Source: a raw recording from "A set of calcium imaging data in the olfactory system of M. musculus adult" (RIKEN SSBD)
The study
In vivo two-photon GCaMP imaging of the adult mouse olfactory system (sensory neuron cell bodies, their axon terminals in glomeruli, and mitral/tufted cells), comparing activity during nasal airflow (natural breathing, artificial sniffing or continuous flow) and during odors.

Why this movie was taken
It is one of a series of short scans of the dorsal olfactory bulb in an anesthetized mouse, recording ongoing activity of mitral/tufted cell dendrites in glomeruli with GCaMP3 (brighter when calcium rises). No odor is listed; sniff times and the airflow condition are unknown. Both panels show the same 509 x 56 µm strip, 0.66 µm per displayed pixel (enlarged 3x). Top: fluorescence, gray, fixed contrast, gamma 0.8, lightly smoothed. Bottom: dF/F against the whole-movie mean, 5 µm blur: black no change, red +12%, yellow +32%, white +60% or more, blue -10%, cyan -20%. There are 120 frames, 0.061 s apart, 0.0 to 7.3 s. Because the reference is the movie's own mean, colors are not changes from a resting baseline. Detector offset is not subtracted, and motion and bleaching are not corrected, so drift can also produce color. No individual structures are labeled.

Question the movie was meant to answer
Without a listed odor, does fluorescence in the strip change over time, and if so where, when and with any regular rhythm?

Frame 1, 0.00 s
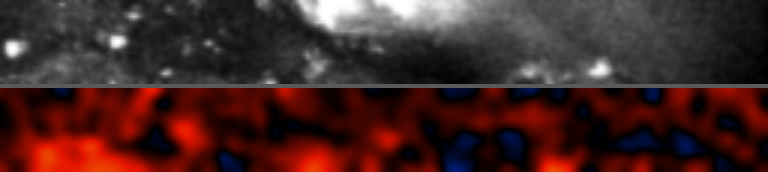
Mitral and tufted cells are the output neurons of the olfactory bulb. Typically each sends one apical dendrite into a single glomerulus, where its tuft receives glutamate from the axons of sensory neurons sharing one odorant receptor, while periglomerular and short-axon cells shape that input. In other work, nasal airflow alone can drive this circuit, partly because some sensory neurons respond to mechanical force, and bulb activity often follows breathing. GCaMP3 reports the resulting calcium entry but smooths fast spiking, so this scan can test for slow, rhythmic or glomerulus-restricted activity without a listed odor, though not its cause.

At the start, calcium appears modestly above the movie's average in much of the neuropil, most strongly in a patch of dim neuropil at the strip's edge, near the end with two compact bright bodies. Those bodies, roughly 10 µm across, are probably juxtaglomerular or tufted somata. The large, intensely bright mass may be a dense dendritic tuft, but brightness there also reflects indicator content and is not itself activity. The patchy elevation could be the tail of a spontaneous or airflow-driven event. Because one frame has no time course, early bleaching, noise or tissue motion could equally explain it.

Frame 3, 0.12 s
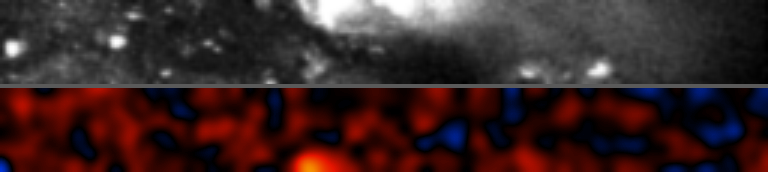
Calcium in the dim neuropil near the two compact somata appears to be falling: the patch raised at the start weakens over two successive frames and is close to the movie's average by 0.12 s. This would fit the end of an event whose onset came before the recording, as calcium is pumped out of dendrites and leaves GCaMP3. The patch loses about a tenth of its fluorescence. Its true resting level is unknown, and GCaMP3 took only about 0.2 s to decay in beating heart cells [PMC4630588], so this speed does not argue against calcium. Noise or slight focal movement may still contribute.

A second site behaves differently. The edge-side part of the small irregular cluster near the large bright mass stays raised throughout and is strongest now, at up to about 24% above the mean. Its persistence makes pure noise less likely, and it could be a soma or part of a glomerular tuft cut off by the scan. The somata hold their positions, which argues against a large sideways shift. The interval is too short to show any rhythm.

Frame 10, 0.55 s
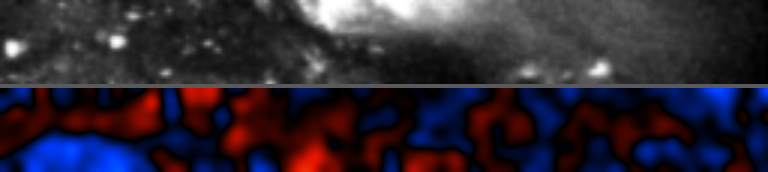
Calcium in the dim neuropil near the two compact somata goes through a small cycle and then falls as one unit. The patch dips slightly at 0.18 s, rises about 5% above the movie's mean at 0.31 s, and by 0.49 s a smooth dome about 80 µm wide drops below it, deepening to roughly 12% below at 0.55 s. That size and shared timing fit the tuft of a single glomerulus, probably cut by the scan edge and now between bouts of input. Being below the mean implies it is brighter at other times, not that it is inhibited. The fall from 0.31 to 0.55 s is gradual enough for GCaMP3, and the somata stay in place, so calcium is a reasonable reading, though focal movement remains possible.

The small irregular cluster stays above the mean in every frame despite a brief weakening near 0.25 s, and is strong again at 0.49 s while the patch is falling. The two sites therefore diverge, which favors local over strip-wide change. One dip and recovery cannot establish a breathing rhythm.

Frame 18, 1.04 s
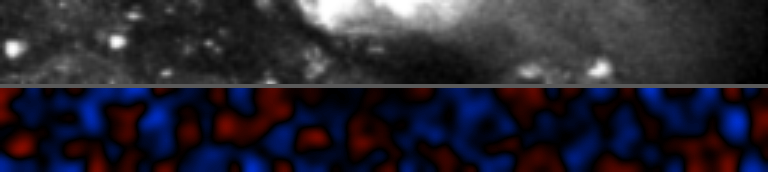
The dim neuropil beside the two compact somata keeps fluctuating as one unit, and it now looks like a local calcium rhythm. It swings from below the movie's mean to about 12% above it on average, nearly 20% at its brightest point, in a single frame at 0.61 s. It is back near the mean by 0.74 s, low again by 0.86 s, about 8% above at 0.98 s and near the mean at 1.04 s. A synchronous burst of sensory input to mitral and tufted dendrites could raise GCaMP3 this fast. The decline, spread over about 0.2 s, is within its range if the dendrites rest well below the movie's mean.

Tissue movement with each breath is the main alternative. Between 0.55 and 0.61 s, however, the two neighboring somata change by less than 2% while the patch gains about 20%, so movement would have to spare cells right beside it. The two main rises are about 0.37 s apart, within an anesthetized breathing range, but two do not establish a rhythm. The irregular cluster stays raised until about 0.98 s and then reaches the mean. The large bright mass shows no clear event.

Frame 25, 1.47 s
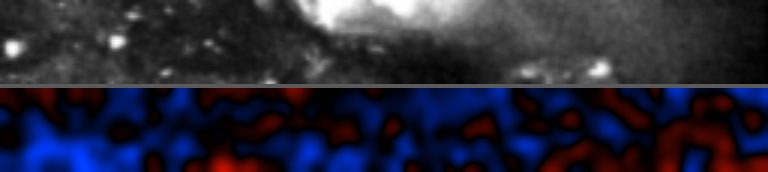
The glomerulus-sized patch of dim neuropil beside the two compact somata now repeats its cycle. It is low at 1.17 s, up to about 15% below the movie's mean, recovers by 1.29 s, averages about 7% above at 1.35 s, and is low again by 1.47 s. Its low points, near 0.55, 0.86 and 1.17 s, come about 0.3 s apart, close to 3 per second. That fits breathing under anesthesia, which other work puts at 2–4 per second, with bulb output neurons locked to it even without odor [PMC7378796]. No breathing trace is available here to confirm it.

Breath-locked input to mitral and tufted dendrites is the simpler reading. The whole patch brightens and dims together, its domed border lies within 1–2 µm of the same place in high and low phases, and the neighboring somata stay almost constant. A glomerulus sliding through focus would more likely shift its border or its neighbors, although pure movement in depth is not excluded. At 1.41 s slightly raised signal spreads across much of the strip and then disappears within one frame, too brief to be shared calcium. The irregular cluster has dropped slightly below the mean, ending its early raised period.

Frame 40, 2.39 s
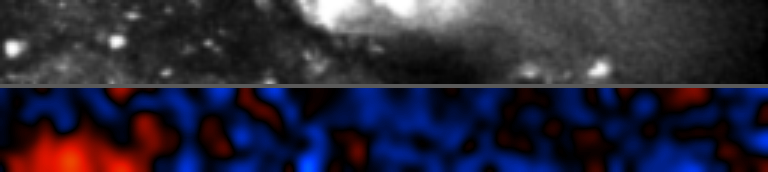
The dim neuropil beside the two compact somata keeps cycling, and one of its strongest rises falls in this interval. From a low at 1.53 s the patch climbs within two frames to about 14% above the movie's mean, just over 20% at its brightest point, at 1.66 s. It declines over the next four frames to a low at 1.90 s. Further high points follow at 2.02 and 2.39 s, with a low at 2.21 s between. The highs near 0.61, 0.98, 1.35, 1.66, 2.02 and 2.39 s average 0.36 s apart, about 2.8 per second. That is within a plausible anesthetized breathing range, but no breathing trace confirms it.

The patch also separates from its surroundings: much of the strip is slightly low at 2.39 s while the patch is about 10% high. Uniform brightness flicker therefore cannot explain it. A quick rise followed by a slower fall, as at 1.66 s, suits a burst of sensory input to the dendrites followed by calcium clearance. Movement through focus is less likely, because the somata beside the patch do not follow it. The small irregular cluster stays about 5–10% low throughout, across the patch's highs and lows.

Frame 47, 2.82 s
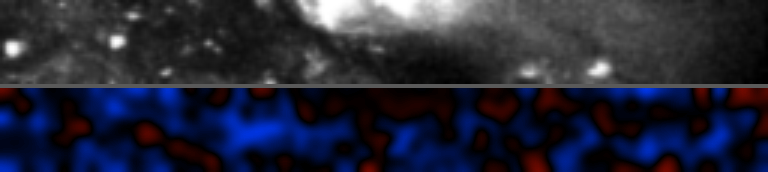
The dim neuropil beside the two compact somata completes another full cycle with the shape expected of calcium. The patch falls over three frames from its 2.39 s high, through the movie's mean near 2.52 s, to about 8% below on average, and more than 15% at its lowest point, at 2.58 s. It is about 7% above by 2.70 s and slightly below the mean at 2.82 s. Across the cycles so far the rise takes about 0.12 s and the fall about 0.2 s, which suits bursts of breath-locked input to mitral and tufted dendrites followed by slower clearance and unbinding from GCaMP3. Tissue moving unevenly through focus with each breath could give a similar waveform, but the neighboring somata show no matching change.

Six cycles from 0.61 to 2.70 s average about 0.35 s, or 2.9 per second. The irregular cluster stays low from 2.39 to 2.58 s through the patch's high and low phases, so it does not share this rhythm here.

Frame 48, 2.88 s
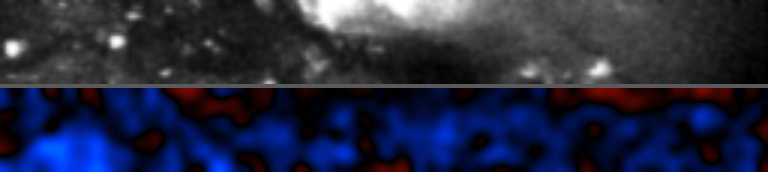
The dim neuropil beside the two compact somata drops into its low phase again, as one broad dome about 9% below the movie's mean on average and 13% at its lowest, completing the fall that began near 2.70 s. This low comes about 0.3 s after the one at 2.58 s, so the roughly 3-per-second rhythm continues.

The shape of this fall does not decide its cause. The signal drops a little at first and then faster, where simple calcium clearance would be steepest just after the peak. But single frames carry noise of about 2%, and the earlier falls are on average close to steady. Sensory input that ends gradually, followed by clearance, would look the same at this frame rate. The two somata next to the patch hold their place and brightness, so tissue movement remains the less likely explanation.

Much of the strip is also slightly low, but only this patch deepens sharply, so general dimming does not explain it.

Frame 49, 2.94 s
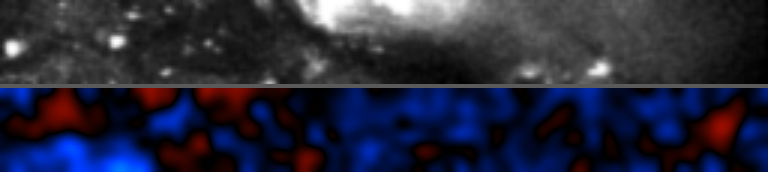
The dim neuropil beside the two compact somata is holding its low phase for a second frame, at about 8% below the movie's mean on average and 14% at its lowest. It shows no start of the next rise. A low phase of about two frames matches the one at 1.17–1.23 s and fits the roughly 3-per-second rhythm, so the patch is probably between bouts of breath-locked input.

The low zone looks flatter than the rounded dome at 2.88 s, stretching over about 90–100 µm along the strip's edge, while neuropil just inside it, between the somata, is slightly above the mean. That inner change averages only about 3% and is no larger than the frame-to-frame flicker elsewhere. It therefore does not show that the glomerulus edge has moved; over the cycles so far the patch keeps the same border in its high and low phases.

The dark neuropil beneath the large bright mass shows only small, unsustained changes, giving no evidence that it joins the rhythm. The irregular cluster is now slightly above the mean after more than a second below it.

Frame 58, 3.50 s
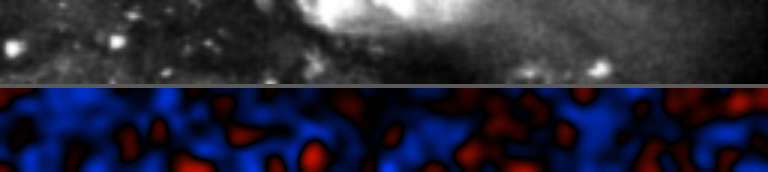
The dim neuropil beside the two compact somata completes one cycle and a weaker second one. It leaves its trough at 3.01 s, averages about 8% above the movie's mean by 3.07 s, fades over the next two frames, and is about 7–10% low at 3.31 s. The high comes about 0.37 s after the one at 2.70 s, so the rhythm persists. A smaller high of about 5% follows at 3.37 s and is gone by 3.50 s. Uneven sensory input from breath to breath could explain this. The strip-wide lift at 3.13 s lasts too briefly to be read as shared calcium entry.

The small irregular cluster behaves differently. A spot about 16 µm across there, just above the mean at 2.94 s, climbs over about a quarter of a second and stays roughly 8–10% raised, up to 14% at its center, from 3.19 to 3.50 s, straight through the patch's trough. This is the site that was also raised during the first second, so it is undergoing a second slow episode. Such a time course suits calcium in a small soma or tuft fragment, although slow focal drift could also sustain it.

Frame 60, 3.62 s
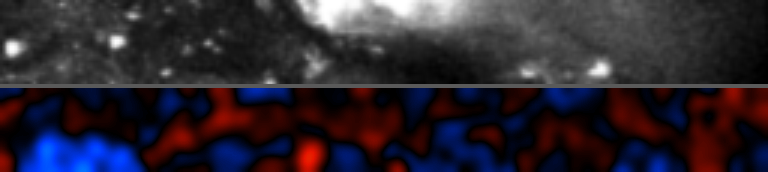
The dim neuropil beside the two compact somata enters its low phase again, even though the preceding rise was weak. The patch is about 5% below the movie's mean at 3.56 s, and by 3.62 s a dome roughly 75–80 µm wide averages 9% below, about 14% at its lowest. This low comes about 0.3 s after the one at 3.31 s, so the roughly 3-per-second timing holds while cycle size varies. A weak bout of input, with dendritic calcium continuing to fall toward a lower baseline, could do this. Much of the surrounding strip brightens slightly meanwhile, so general dimming is not the cause.

The small irregular cluster stays raised, reaching about 18% at its center at 3.56 s and easing slightly by 3.62 s. Its elevation has now lasted over 0.4 s, longer than one cycle of the patch, and it shows no trace of the patch's rhythm. This strengthens the case for a slower, local calcium event in a soma or tuft fragment, though focal drift remains possible.

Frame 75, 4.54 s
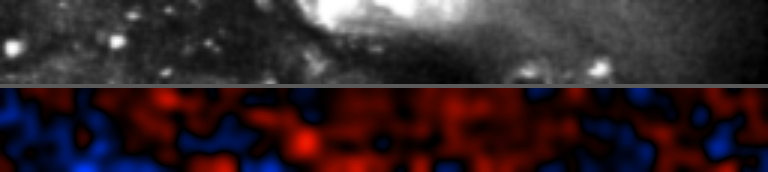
The dim neuropil beside the two compact somata keeps cycling, but its strength varies. It is modestly raised at 3.74–3.80 s, low again by 3.93 s, and about 11% above the movie's mean, up to 18% at its brightest point, at 4.05 s. It then declines over four frames to a low at 4.29 s, rises slightly by 4.48 s, and starts down again at 4.54 s. The 3.93 and 4.29 s lows are 0.37 s apart, consistent with breathing. The 4.05 s cycle rises in one frame and falls over about 0.25 s, as breath-locked dendritic input followed by calcium clearance would. Movement through focus is less likely, since the somata stay nearly constant through it.

The small irregular cluster comes down more slowly. It is still raised at 3.80 s, weaker at 3.93 s, at the mean by 4.05 s and low by 4.23 s. That gradual decline suits calcium clearance from a soma or tuft fragment. A spot brightens there again at 4.54 s, but lies slightly deeper inside the strip. Much of the neuropil around the large bright mass lifts at the same time, so this is not yet a second event of this kind within the interval.

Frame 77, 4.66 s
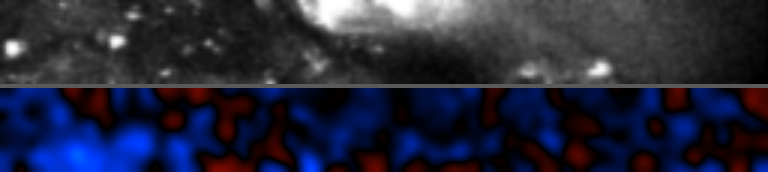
The dim neuropil beside the two compact somata settles into a full low phase. It was already slightly low at 4.54 s, deepens to about 8% below the movie's mean on average and 15% at its lowest at 4.60 s, and stays there at 4.66 s. The dip at 4.54 s was therefore the start of this trough, about 0.37 s after the 4.29 s low and still compatible with breathing.

The deeper lows keep returning to a similar level, even after weak rises, while peak heights vary. That could be a low calcium level between bouts, topped by uneven breath-locked input to mitral and tufted dendrites.

The lift around the large bright mass vanishes in one frame, too fast and too widespread to be read as calcium in one structure. The spot near the irregular cluster goes with it, so neither supports a local calcium event. Much of the strip is now slightly low, but less than the patch.

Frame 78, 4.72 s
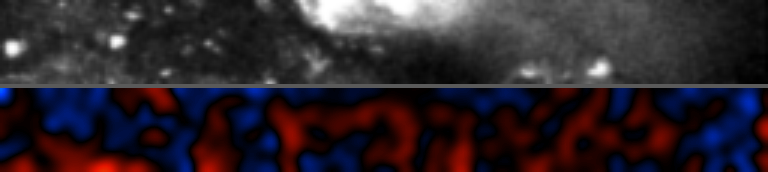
The dim neuropil beside the two compact somata leaves its trough abruptly and starts another rise. Its edge goes from about 15% below the movie's mean to roughly 10–13% above it within one frame, while the patch as a whole averages only about 4% above. The rise comes about 0.3 s after the weak one at 4.42 s, so the roughly 3-per-second rhythm continues.

The rise is confined to a shallow band along the strip's edge, while neuropil just inside, between the somata, stays slightly low. This fits a glomerulus-sized structure centered mostly outside the scan. A synchronous burst of sensory input to mitral and tufted dendrites could raise GCaMP3 this quickly. Tissue moving through focus with a breath could too, so the rise alone does not separate them.

Neuropil around the large bright mass also lifts modestly, but similar lifts have vanished within one frame, so it is not yet evidence of shared calcium entry.

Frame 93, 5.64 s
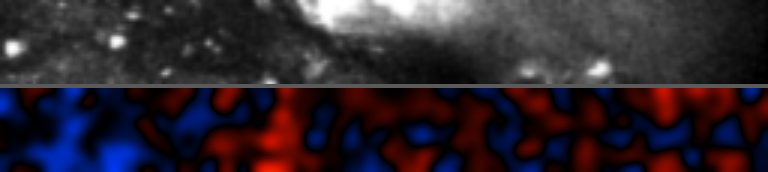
The dim neuropil beside the two compact somata keeps its roughly 3-per-second rhythm, beginning with one of its strongest highs and including a deep trough. The rise that started at 4.72 s reaches about 12% above the movie's mean, 17% at its brightest point, at 4.78 s. The patch is low at 4.97 s, about 9% above at 5.09–5.15 s, and falls over three frames to 10% below, 18% at its lowest point, at 5.34 s. A further high of about 6% comes at 5.46 s and a mild low at 5.64 s. The patch loses about a sixth of its fluorescence in 0.18 s after 5.15 s. GCaMP3 could dim this fast if resting calcium lies well below the movie's mean. The deeper trough also suggests there is no fixed floor between bouts.

A tiny bright structure at the strip's edge, inside the patch, brightens and fades with it. It looks like part of the same dendritic tuft sharing its calcium signal, and the somata show no obvious shift.

Neuropil between the somata and the large bright mass is raised at 5.64 s while the patch is low, but this is not yet sustained.

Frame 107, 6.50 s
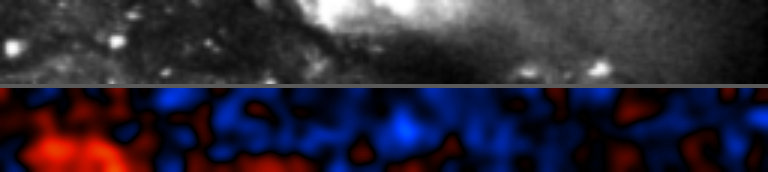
The dim neuropil beside the two compact somata continues its uneven cycle and ends on one of its stronger rises. It averages about 5% above the movie's mean at 5.77 s, falls steadily to about 9% below at 6.01 s, and is partly recovered by 6.07 s. A high of about 6% follows at 6.13 s. The patch sinks to about 10% below, 14–15% at its lowest, by 6.32–6.38 s, then reaches about 12% above, 17% at its brightest point, at 6.50 s. Lows still return about every 0.37 s, compatible with breathing.

The last rise adds about a quarter to the patch's fluorescence within 0.12 s, which synchronous calcium entry into mitral and tufted dendrites can do. The neighboring somata change by only 1–2%. The tiny edge structure is bright at the highs and faint in most lows. It has already brightened at 6.07 s, when the patch as a whole is only starting to recover.

Much of the strip is slightly low at 6.50 s, confirming that this rise is local. The raised neuropil between the somata and the large bright mass shrinks by 5.77 s and largely fades by 6.07 s, giving no clear second event.

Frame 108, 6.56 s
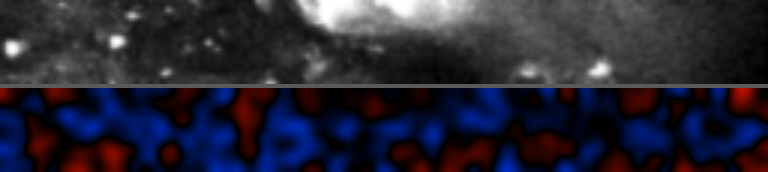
The dim neuropil beside the two compact somata loses most of its rise within one frame, going from about 12% above the movie's mean at 6.50 s to about 3% above, with up to 7% remaining at its edge. The neuropil just inside, between the somata, slips slightly below the mean. The surrounding strip shows only mixed, weak flicker, so general dimming does not explain the fall.

This decline is steep straight after the peak, the shape expected if dendritic calcium entry stops and clearance begins. Nearly half of the rise from the preceding trough goes in 0.06 s, which is fast for GCaMP3, but one frame carries noise of about 2% and the patch's resting level is unknown. The fall near 2.88 s sped up instead, so the shape of single declines does not identify the cause. The two somata also dim by 2–4% in this frame, so a small brightness or focus change may add to the drop without accounting for most of it. The tiny edge structure weakens in place with the patch.

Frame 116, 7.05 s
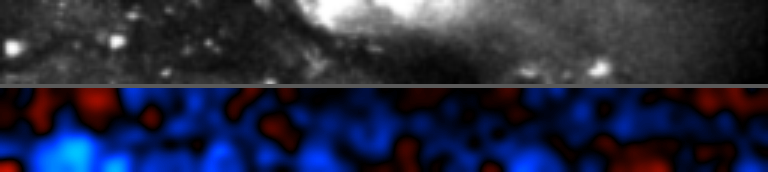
The dim neuropil beside the two compact somata completes another cycle and ends in its deepest trough so far. The fall from the 6.50 s peak continues to just below the movie's mean by 6.63 s and about 9% below, 13% at its lowest, by 6.75 s. The patch then makes only a weak rise, averaging about 2% above at 6.81 s with a spot near 8%, and sinks to 13% below, nearly 20% at its lowest, by 7.05 s. Lows at 6.38, 6.75 and 7.05 s keep the roughly 3-per-second, breathing-compatible rhythm. A weak rise followed by a deep low suits one small bout of sensory input, with dendritic calcium draining further before the next.

Neuropil just inside, between the somata, is about 1% above the mean in these lows, no more than its ordinary flicker, and over earlier lows it is as often below the mean as above. It therefore gives no good evidence for a shifting glomerulus edge or for inhibition between dendrites. The tiny edge structure again follows the patch, fading in its lows. The large bright mass still shows no sustained event.

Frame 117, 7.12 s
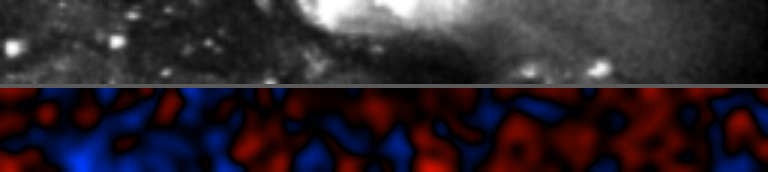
The dim neuropil beside the two compact somata is starting to come out of its trough but has not begun a clear new rise. It recovers from 13% below the movie's mean on average to about 4% below, with its deepest part still about 10% low, leaving a shallower low zone at the strip's edge. Much of the strip shifts from slightly low to slightly raised in the same frame, by about 2–3%, so part of this recovery is probably a shared brightness change rather than calcium entering this glomerulus-sized patch. Because the patch stays low while its surroundings lift, its trough remains local.

The neuropil just inside, between the somata, barely changes, so the recovery belongs to the patch. The tiny edge structure brightens slightly without moving, as it would if it shares the patch's calcium. The strip-wide lift is too brief to show activity around the large bright mass.

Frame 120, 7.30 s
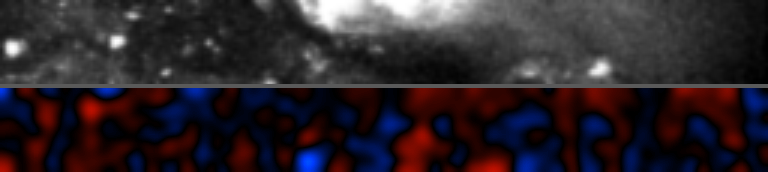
The dim neuropil beside the two compact somata completes one last rise. From about 4% below the movie's mean, it averages 7% above at 7.18 s, up to 13% at its brightest point, stays raised at 7.24 s while much of the strip dips slightly, and is near the mean at 7.30 s. The rise is therefore local. Its peak follows the 6.81 s one by 0.37 s, and counting weak rises, 19 cycles since 0.61 s average 0.35 s, or 2.9 per second.

Such a steady pace with uneven size suits breathing. Across the recording the patch rises in about 0.12 s and falls in about 0.21 s. Every part of it brightens together by about a quarter in the displayed image, its border stays within 1 µm, and the neighboring somata differ by only 1–2% between highs and lows. Breath-locked calcium in the dendrites of one glomerulus fits this better than tissue moving through focus, which is not excluded without a breathing trace or a calcium-insensitive marker.

The irregular cluster stays low throughout, so it does not share this rise. The large bright mass shows no sustained event, leaving the clearest rhythm confined to this glomerulus-sized patch.

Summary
Mitral and tufted cells gather sensory axon input through dendritic tufts in glomeruli, where local interneurons shape it. GCaMP3 reports calcium entering these dendrites. In other work, anesthetized mice breathe at 2–4 per second and bulb output neurons lock to that rhythm without odor [PMC7378796].

Here, one patch of dim neuropil beside two compact somata, about 80–90 µm wide, rose and fell throughout. It is probably part of one glomerulus cut by the scan edge. From 0.61 to 7.18 s it made 19 cycles at a steady 2.9 per second. Peaks averaged 2–14% above the movie's mean across the patch (up to 21% locally) and troughs 5–13% below (up to 19%). It rose in about 0.12 s and fell in about 0.21 s. The whole patch changed together inside a fixed border, while the adjacent somata changed by only 1–2%. Breath-locked dendritic calcium is therefore more likely than tissue movement, though movement in depth is not excluded. The falls are not too quick for GCaMP3, because the true resting level is unknown.

The small irregular cluster followed a slower course: raised until about 1 s, low from 1.3 to 2.8 s, raised again from about 3.1 to 3.9 s, and back at the mean by 4.05 s. The large bright mass showed no sustained event.

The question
The movie answers the descriptive part. Fluorescence does change without a listed odor, most clearly in the patch beside the two somata, with a regular pace of 2.9 per second and uneven cycle size. The patch is high at 2.39 s while most of the strip is slightly low, and low at 3.62 s while much of the strip is slightly raised. Uniform flicker therefore cannot explain it. The irregular cluster's raised spot at 3.62 s shows a separate, slower change without that rhythm. Three other recordings of the series show a weaker rhythm of 2.7–2.9 per second in several territories, as a common breathing drive would give. Whether breathing drives it remains unproven without sniff times.

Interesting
1. The rhythm is confined to one glomerulus-sized patch. Its sensory neurons might be unusually airflow-sensitive, or respond to a trace odor in the air. I am confident it is local and fairly confident it is calcium, but unsure of the drive. Test by recording breathing with a calcium-insensitive red marker, then blocking airflow while the mouse breathes through a tracheal tube: movement should persist, airflow-driven calcium should not.

2. The irregular cluster was raised twice, about three seconds apart, each time for longer than a patch cycle. This could be spontaneous firing in a juxtaglomerular soma or tuft fragment. Confidence is moderate that it is local and low about its cause, since focal drift could mimic it. Test with longer, multi-plane recordings, then block glutamate receptors.

3. Patch cycles keep their pace but vary several-fold in height. This could reflect variable breath depth, uneven sensory input or inhibition within the glomerulus. Confidence that height varies is good, because the variation exceeds the noise, but the cause is a guess. Test with constant-size artificial sniffs, then GABA receptor blockers.

